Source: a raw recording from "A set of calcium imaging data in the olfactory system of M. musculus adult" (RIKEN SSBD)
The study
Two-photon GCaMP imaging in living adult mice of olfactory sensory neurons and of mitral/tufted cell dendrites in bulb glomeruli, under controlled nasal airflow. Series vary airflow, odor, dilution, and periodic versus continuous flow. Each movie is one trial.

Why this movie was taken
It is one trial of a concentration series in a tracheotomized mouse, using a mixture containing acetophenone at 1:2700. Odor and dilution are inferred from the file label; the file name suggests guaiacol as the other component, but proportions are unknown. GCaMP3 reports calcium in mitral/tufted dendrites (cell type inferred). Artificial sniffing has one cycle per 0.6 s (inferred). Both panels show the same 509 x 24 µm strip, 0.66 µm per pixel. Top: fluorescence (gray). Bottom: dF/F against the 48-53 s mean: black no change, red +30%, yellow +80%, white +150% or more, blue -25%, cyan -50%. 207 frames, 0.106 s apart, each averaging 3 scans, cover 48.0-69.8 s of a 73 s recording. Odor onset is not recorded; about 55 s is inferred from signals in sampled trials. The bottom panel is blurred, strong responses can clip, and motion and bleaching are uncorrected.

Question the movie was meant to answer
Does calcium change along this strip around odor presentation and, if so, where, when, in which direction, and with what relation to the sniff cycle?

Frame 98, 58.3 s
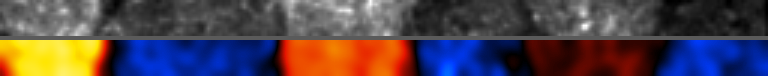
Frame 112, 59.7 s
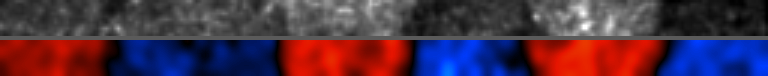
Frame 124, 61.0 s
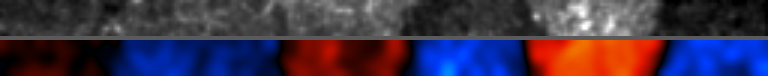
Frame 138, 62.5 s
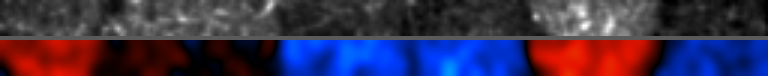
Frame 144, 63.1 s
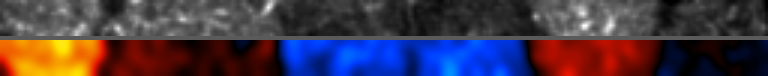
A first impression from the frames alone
An early responder stays silent below rest for over 12 s, while the other two early responders come back. Seen: this glomerulus rises at 55.2 s with both ends and peaks near +100%. From about 57.5 s it sits near -20 to -25% with almost no sniff swing until the movie ends. Both ends, also first-frame responders, are re-excited from about 62.5-63 s, and the middle, silenced about 4 s later than this one, regains its rhythm. Recovery is therefore not set by being an early responder or by time since silencing. Bleaching is unlikely because surrounding tufts brighten. Inference: a receptor with very high affinity may leave its neurons blocked by residual odor, or inhibition specific to this glomerulus may persist.

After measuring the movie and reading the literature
One smell-processing unit stays silent after odor
In one mouse, in three of three trials, one processing unit in the brain's first smell center answered an odor mixture with a burst of about two seconds, then lost nearly all of its breathing-linked rhythm and stayed below its resting level for the 12 or more seconds left in the movie, while a neighbor that had switched on and off at almost the same time came back.

What could not be tested comes first: no blank air, no sensory-terminal imaging, no blockers, no second animal, and no recording long enough to see this glomerulus recover. The cause is therefore open.

What is seen is clear. Glomeruli in this strip pulse with each artificial sniff before odor. In the main movie glomerulus D fires in the first responding frame, 55.2 s, halves by 56.7 s and is below rest from 57.3 s. At 63-69.8 s its rhythm is 0.009 of its brightness against 0.19 before odor; an added rhythm of 0.02 would have been found. A trace of about 0.01 in the core keeps the old phase in both acetophenone trials, so the loss is nearly but not provably complete. Neighbors go on pulsing in the same frames. D stays dark to the end in 3 of 3 trials, with two dilutions and a second mixture, yet is rhythmic at the start of each.

The best comparison is one pair. F, at the right end, falls within about 0.5 s of D in all three trials and is silent too, but restarts at 62.4, 62.4 and 64.5 s. The left end is a weaker comparator than the reader thought: with acetophenone it barely goes below rest. So being early, or when silence began, does not predict return for this pair.

Artefact is unlikely but not excluded. In the main movie three patches end brighter than rest, which argues against bleaching. Lateral shift is at most half a micrometer. D's texture matches its baseline less well when silent, but that change comes with the silencing and C shows it too. Averaging three scans cannot erase a 0.6 s rhythm in one patch alone. The 12 s is a lower bound set by the end of the excerpt.

I favor lost sensory input, at about even odds, because the airflow signal itself nearly disappears and reduced input usually accompanies mitral/tufted suppression. Against this, another study finds adaptation in the bulb's output, the contrasting glomerulus B loses up to half of its own rhythm, and D drops again at about 60.5-63 s. Residual odor remains possible: threefold dilution did not move the return of A, B or F, but C returned 0.63 s sooner, as that idea predicts.

The nearest paper opened, PMC4585128, reports minutes-long peripheral habituation after odor. New here is the near-silent resting rhythm and unequal return in a matched pair. The likely source paper could not be opened and may plot it.

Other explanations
1. Residual odor still blocking a very sensitive receptor (about 30%). For: A and F are re-excited from 62.4 s as if released by falling odor; C returns 0.63 s earlier at the weaker dose. Against: no shift in A, B or F. Not excluded.

2. Persistent inhibition specific to D (about 14%). For: level below rest; a second drop near the presumed odor end. Against: it would have to remove at least about nine tenths of the rhythm for 12 s, while B, the likely inhibited patch, keeps half or more of its own in the acetophenone trials. No blocker test.

3. Long mitral/tufted afterhyperpolarization or other intrinsic change (about 4%). Untested.

4. Bleaching, depth shift, indicator or display artefact (about 2%). For: D's texture match is lower than F's during silence; depth was not measured. Against: in the main movie A, B and F end brighter than rest in the same frames; lateral shift at most 0.8 px; the fall is locked to a burst in 3 of 3 trials; D is rhythmic at the start of every trial.

5. Airflow failure (under 1%). Against: neighbors keep the sniff rhythm in the same frames.

Could processing have made it? Each frame averages 3 scans in 0.106 s, so a 0.6 s cycle still has over five frames; averaging cannot remove a rhythm from one patch and leave it next door. Light smoothing and 4 µm blur can only mix patch edges, which may explain D's right margin. A fixed black point exaggerates the gray-scale fall, so -0.55 is not a physiological number. The excerpt ends at 69.8 s of 73 s, so 12 s is a lower bound set by the cut. There is no projection over depth in the description.

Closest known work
Nearest paper opened: PMC4585128 (passages). Mitral/tufted GCaMP2 after 30 s of odor; responses reduced for minutes and back by 6 min, attributed to the periphery. Same: odor reduces later glomerular activity well beyond its end. Differs: it measures test-odor responses about 15-30% smaller. Left as new here: near-loss of the resting sniff rhythm after a short odor, and two glomeruli with almost the same switch-on and fall but different return.

Lecoq, Tiret and Charpak 2009 (PMC6666444): could not be opened. According to PMC4585128 it found fast peripheral adaptation of glomerular responses at high odor concentration in anesthetized rats. Possibly closer; unknown whether it shows unequal recovery.

PMC8059884 (passages): suppressed mitral/tufted calcium nearly always comes with suppressed glutamate; the passages read concern odor and up to 500 ms after.

PMC7198493 (passages): sensory neurons lacking OMP are silenced by repeated stimuli through sustained depolarization. Mechanism precedent in knockout tissue only.

PMC11908152 (passages): more sensitive mitral/tufted glomeruli respond less at high concentration; modeled with bulbar inhibition; about response size during odor, explicitly not rapid adaptation.

PMC8474650 (passages): output adapts while input stays relatively stable; speaks against assuming a peripheral cause.

PMC6397952 (passages): mitral/tufted cells responding to concentration decrements; relevant to the return of A and F.

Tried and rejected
Lateral drift: at most 0.8 px. Progressive drift: D's texture change appears with the silencing and then partly recovers. Bleaching: three patches end brighter than rest in the main movie. Display clipping: at most 1.4% saturated and 0.4% black pixels in D. Residual rhythm: at or near the floor, with an in-phase hint of about 1% of brightness in the core, so 'complete loss' was withdrawn. Matching texture between trials gave r 0.41-0.77 without realignment in every patch, so it cannot prove identical focus; patch borders line up. My first threshold for re-entry failed for B, which never stopped pulsing; B was redone by sniff bins. The jump test for onset failed for several patches in the other trials; same-frame onset is claimed for the main movie only.

